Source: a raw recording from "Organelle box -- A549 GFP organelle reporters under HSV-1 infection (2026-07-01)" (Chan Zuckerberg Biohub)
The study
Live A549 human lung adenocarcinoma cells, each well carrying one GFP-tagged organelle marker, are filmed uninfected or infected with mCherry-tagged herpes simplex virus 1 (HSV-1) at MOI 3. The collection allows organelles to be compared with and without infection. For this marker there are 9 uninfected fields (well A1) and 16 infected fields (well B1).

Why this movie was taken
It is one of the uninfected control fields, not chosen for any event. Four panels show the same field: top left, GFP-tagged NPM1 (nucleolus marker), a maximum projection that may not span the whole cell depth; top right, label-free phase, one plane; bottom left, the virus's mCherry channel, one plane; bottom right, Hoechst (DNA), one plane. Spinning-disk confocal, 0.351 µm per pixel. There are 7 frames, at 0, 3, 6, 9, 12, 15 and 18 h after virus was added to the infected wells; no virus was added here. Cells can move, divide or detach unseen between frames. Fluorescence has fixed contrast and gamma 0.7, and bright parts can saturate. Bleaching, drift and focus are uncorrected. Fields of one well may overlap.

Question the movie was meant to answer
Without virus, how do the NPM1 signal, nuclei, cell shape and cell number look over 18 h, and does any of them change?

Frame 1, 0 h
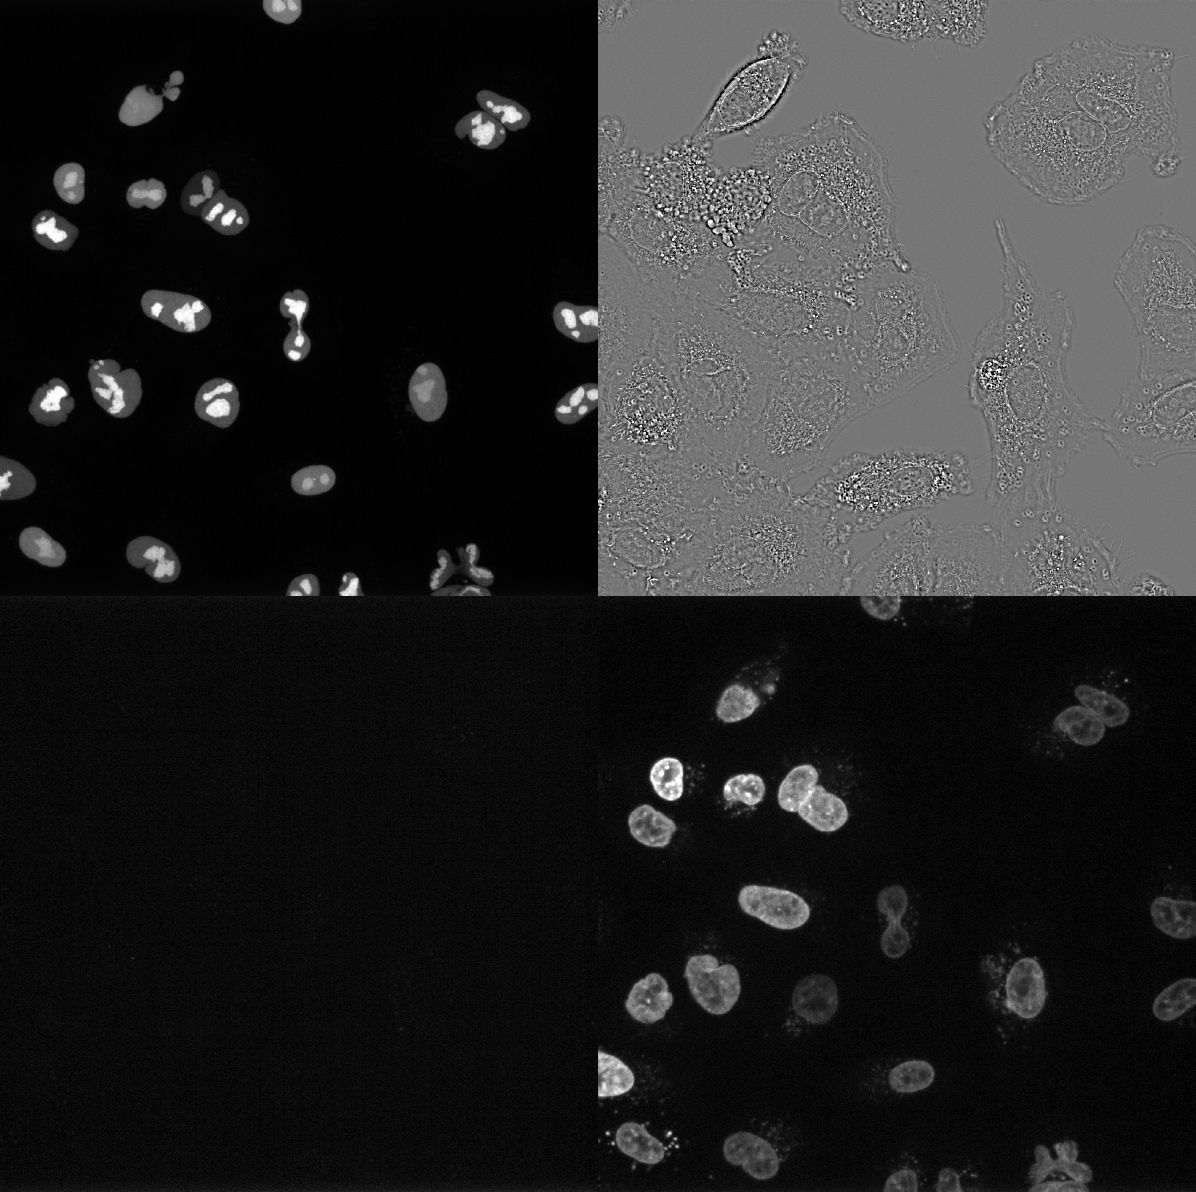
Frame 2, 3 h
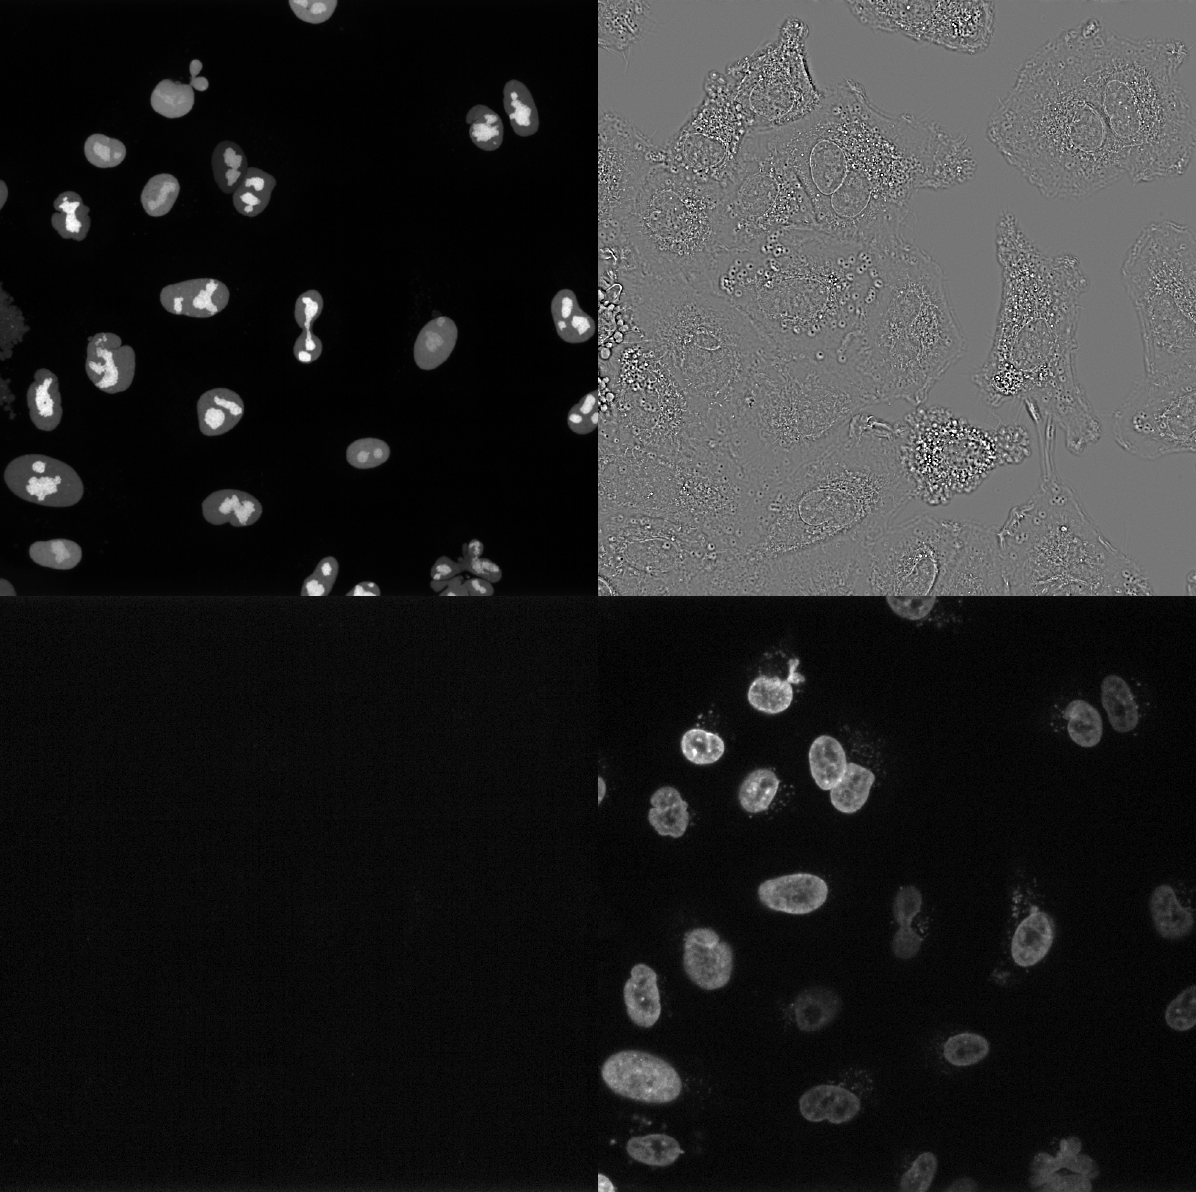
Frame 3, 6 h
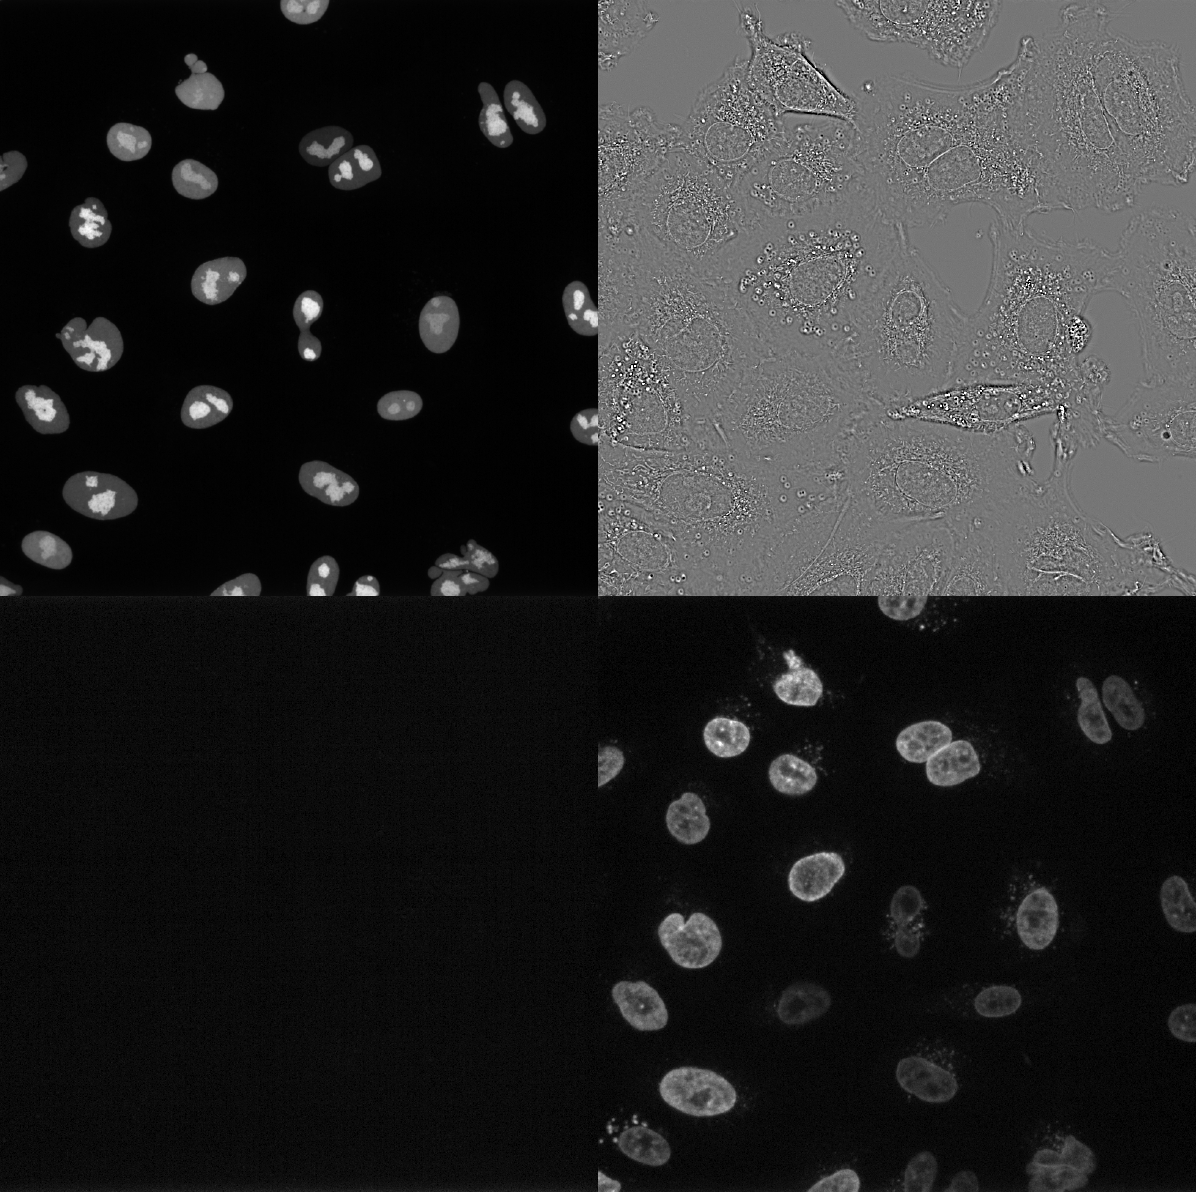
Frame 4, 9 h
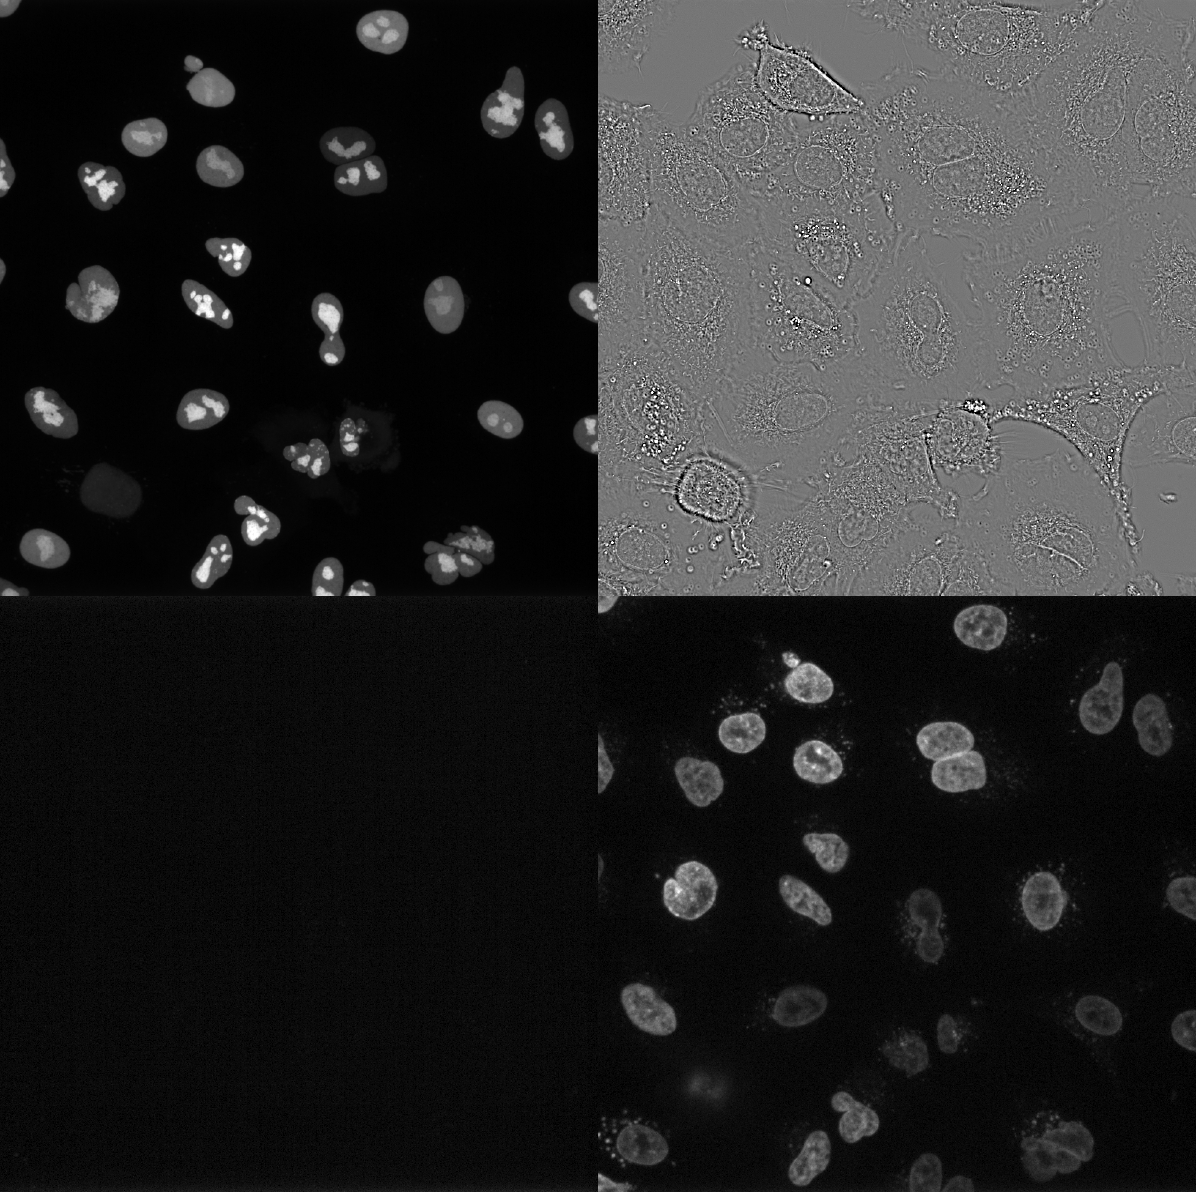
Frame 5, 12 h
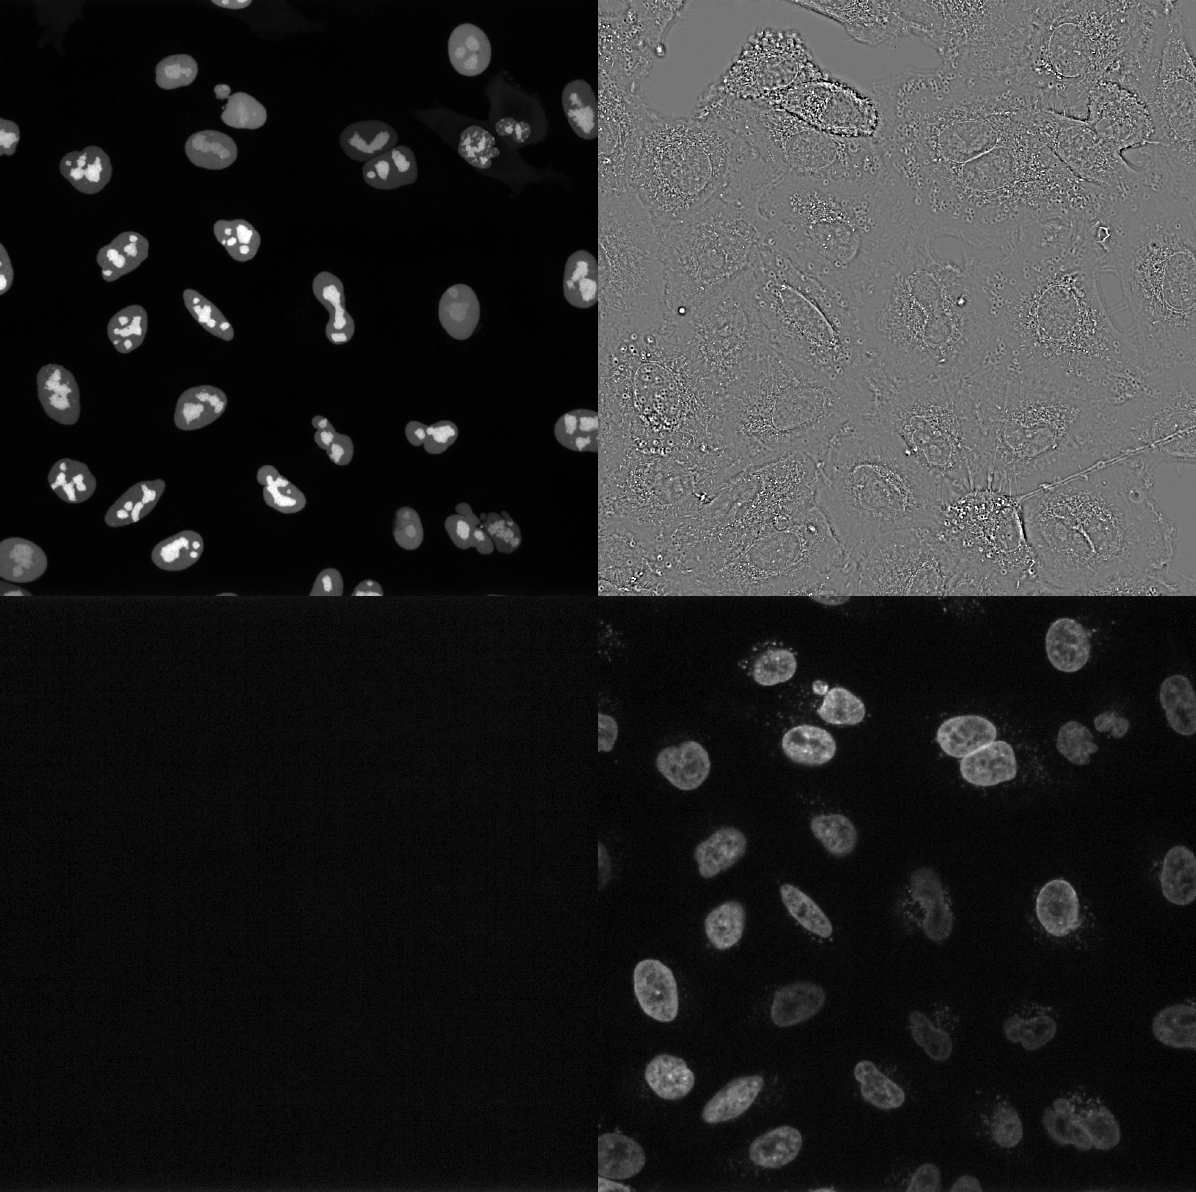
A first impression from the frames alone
The nucleolar bridge through a constricted nucleus empties, refills and breaks again, roughly following neck width. Seen: NPM1 fills the neck at 0-3 h and has left it by 6 h, when the neck is narrowest (about 3.5 µm in my notes). It starts refilling at 9 h and forms a thick strand at 12 h, when the neck is widest (nearly 7 µm). It thins and beads at 15 h. At 18 h it is detached from the upper body, but a rod still fills the neck. The nucleus never divides. Known: the granular component is liquid-like and NPM1 exchanges in seconds. Inference: constriction may act as a reversible gate on nucleolar fusion, a natural capillary-bridge experiment in a living cell. The 18 h state, broken at one end only, suggests pinning to chromatin as well as surface tension. This is one nucleus with seven time points.

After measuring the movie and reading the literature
Nucleolar bridge breaks once, re-forms in dumbbell nucleus
In one uninfected lung cancer cell whose nucleus stays pinched into a dumbbell for 18 hours, the nucleolar strand through the pinch is missing in the 6-hour image and thick again at 12 hours; the nucleolar signal also shifts towards one lobe and back, but why is untested, and the pinch width does not explain it.

What speaks against my own reading comes first. This is one nucleus, seven frames, one clear break. Its total GFP falls 21% from 3 to 6 h and recovers by 9 h, a fall seen in only 1 of 28 matched ordinary nuclei over that interval. Only 38% of the NPM1 lost from the lower lobe and neck reappears in the upper lobe. The image is a maximum projection, so stacking, tilt or material outside the depth may have produced part of the 6 h state. The decisive tests, the 3D stacks and faster filming, could not be run.

Nucleoli behave as slow, viscous droplets held in chromatin. In this uninfected field one A549 nucleus stays pinched into two lobes for 18 h, with a nucleolus across the pinch. The first reader proposed that the neck is a reversible gate.

The sequence is largely real. A thin strand (0.5-0.9 µm) crosses at 0 and 3 h; none is detectable at 6 h (0.77x nucleoplasm); a bead appears at 9 h, a thick strand at 12 h, a beaded one at 15 h and a rod at 18 h. The neck widens in Hoechst too. The strand does not fill the early neck, and the 18 h break is only a dip.

The gate reading is not supported. The neck is about equally narrow at 3 h, with a strand, and 6 h, without one. Neck width does correlate with strand width (0.81, p 0.034), but a wide neck has room for a wide strand and the frames are not independent. In a milder bilobed nucleus of A_1_0 the chain is continuous at the narrowest notch and has gaps at wider ones, though this measurement is rough.

NPM1 also shifts between halves. Measured from the poles, without using the neck, the lower half holds 0.475 at 3 h, 0.239 and 0.234 at 6 and 9 h, and 0.539 at 12 h. The 9-12 h return balances (upper -261k, rest +258k). The lower lobe is smallest at 6 and 9 h, but correlations with lobe fraction are not robust (0.50-0.93), and neck position gives -0.58, p 0.19. I favour a shift and return of nucleolar material with pinching and re-fusion, at about 45%; its cause is untested.

No matched cycle was found in three other uninfected fields; an infected dumbbell is confounded.

The record has no paper. PMC11574006 (opened) already reports nucleolar fission in constrictions and later coalescence. What remains new is one spontaneous, long-lived case, not a gate, and not evidence for pinning.

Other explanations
1) Neck width gates the bridge (about 12%). For: neck width vs strand width at the neck, Spearman 0.81, exact p 0.034, and vs neck peak 0.73, p 0.07 (7 autocorrelated points); the empty frame is among the narrowest. Against: nearly equal neck at 3 h (continuous) and 6 h (empty); a wide neck geometrically admits a wide strand; the partial bridge at 9 h and the dip at 18 h come at necks (4.9, 5.6 µm) wider than the continuous 0 and 3 h states; neck width vs lower NPM1 share is weak (0.02-0.36). A_1_0 bilobed nucleus: continuous at its narrowest notch (7.6 µm, 3 h), gaps somewhere along the axis at 6, 9 and 18 h with notches of 8.1, 9.0, 11.4 µm; its notch is shallow, the axes were set by hand and gaps need not lie at the notch itself.
2) Projection, tilt, stacking in depth or limited z-range produced much of the 6 h change (about 30%). For: the unbalanced 3-6 h budget and the unusual 21% GFP dip that recovers at 9 h. A maximum projection also hides material stacked in z, so it could coexist with real transfer. Against: Hoechst shows the same neck and lobe changes, length is stable, the low lower share persists at 9 h when total GFP has recovered, and the 9-12 h budget balances. Not excluded.
3) Bleaching, saturation or fixed display (under 5%): the strand returns brighter at 12 h with no saturation.
4) Capillary break-up or chromatin pinning as mechanism: untested; the 18 h one-ended break is near resolution.
5) Mitosis or two touching nuclei (under 5%): nucleoplasm is continuous through the neck and both lobes persist in all 7 frames.

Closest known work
Nearest: PMC11574006 (opened, passages read; figures not available). MDA-MB-231 cells with NPM1-mCherry in 2 µm channels: nucleoli protrude into the constriction, elongate, undergo fission while squeezing through, and smaller ones coalesce afterwards (caption of Fig. 1d suggests this). It also uses nuclear area fractions on each side of the constriction. Same: NPM1 bodies stretched, split and re-fused at a nuclear constriction. What is left as new: a spontaneous, unconfined constriction lasting 18 h, with loss and return of a bridge at the same neck, in one nucleus.
PMC6879204 (opened, passages read): nucleoli coalesce like droplets over hours with a growing neck; no pinched nucleus or repeated breakage.
PMC8613291 (opened, passages read): simulation in which chromatin hinders nucleolar coalescence; no nuclear neck.
PMC8981897 (abstract only): small adhesive patterns promote nucleolar fusion; whole-nucleus shape instead of a neck.
PMC13144362 (abstract only): Ki-67 anchors chromatin and shapes nucleoli; relevant to pinning only.

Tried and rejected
Automated dumbbell search in four uninfected movies (60 hits) recovers the known nucleus at all 7 times, but most other hits are touching nuclei, buds or micronuclei, so no population neck-bridge curve could be made. Candidates tracked in A_1_6 and A_1_2 were a budded nucleus, a weakly notched nucleus and a nucleus with a satellite; none gives a matched case. Infected fields do not serve as controls after 0 h because NPM1 disperses. A sliding-constriction idea (rho 0.93 with one partition) fell to 0.50-0.75, none with p below 0.05, with other segmentations, and the neck-position test gave -0.58, p 0.19; kept only as a lead. General dimming as the cause of the 21% dip: not supported (matched ordinary nuclei in the main field, 3-6 h: median 0.00, worst -0.10, n=7).

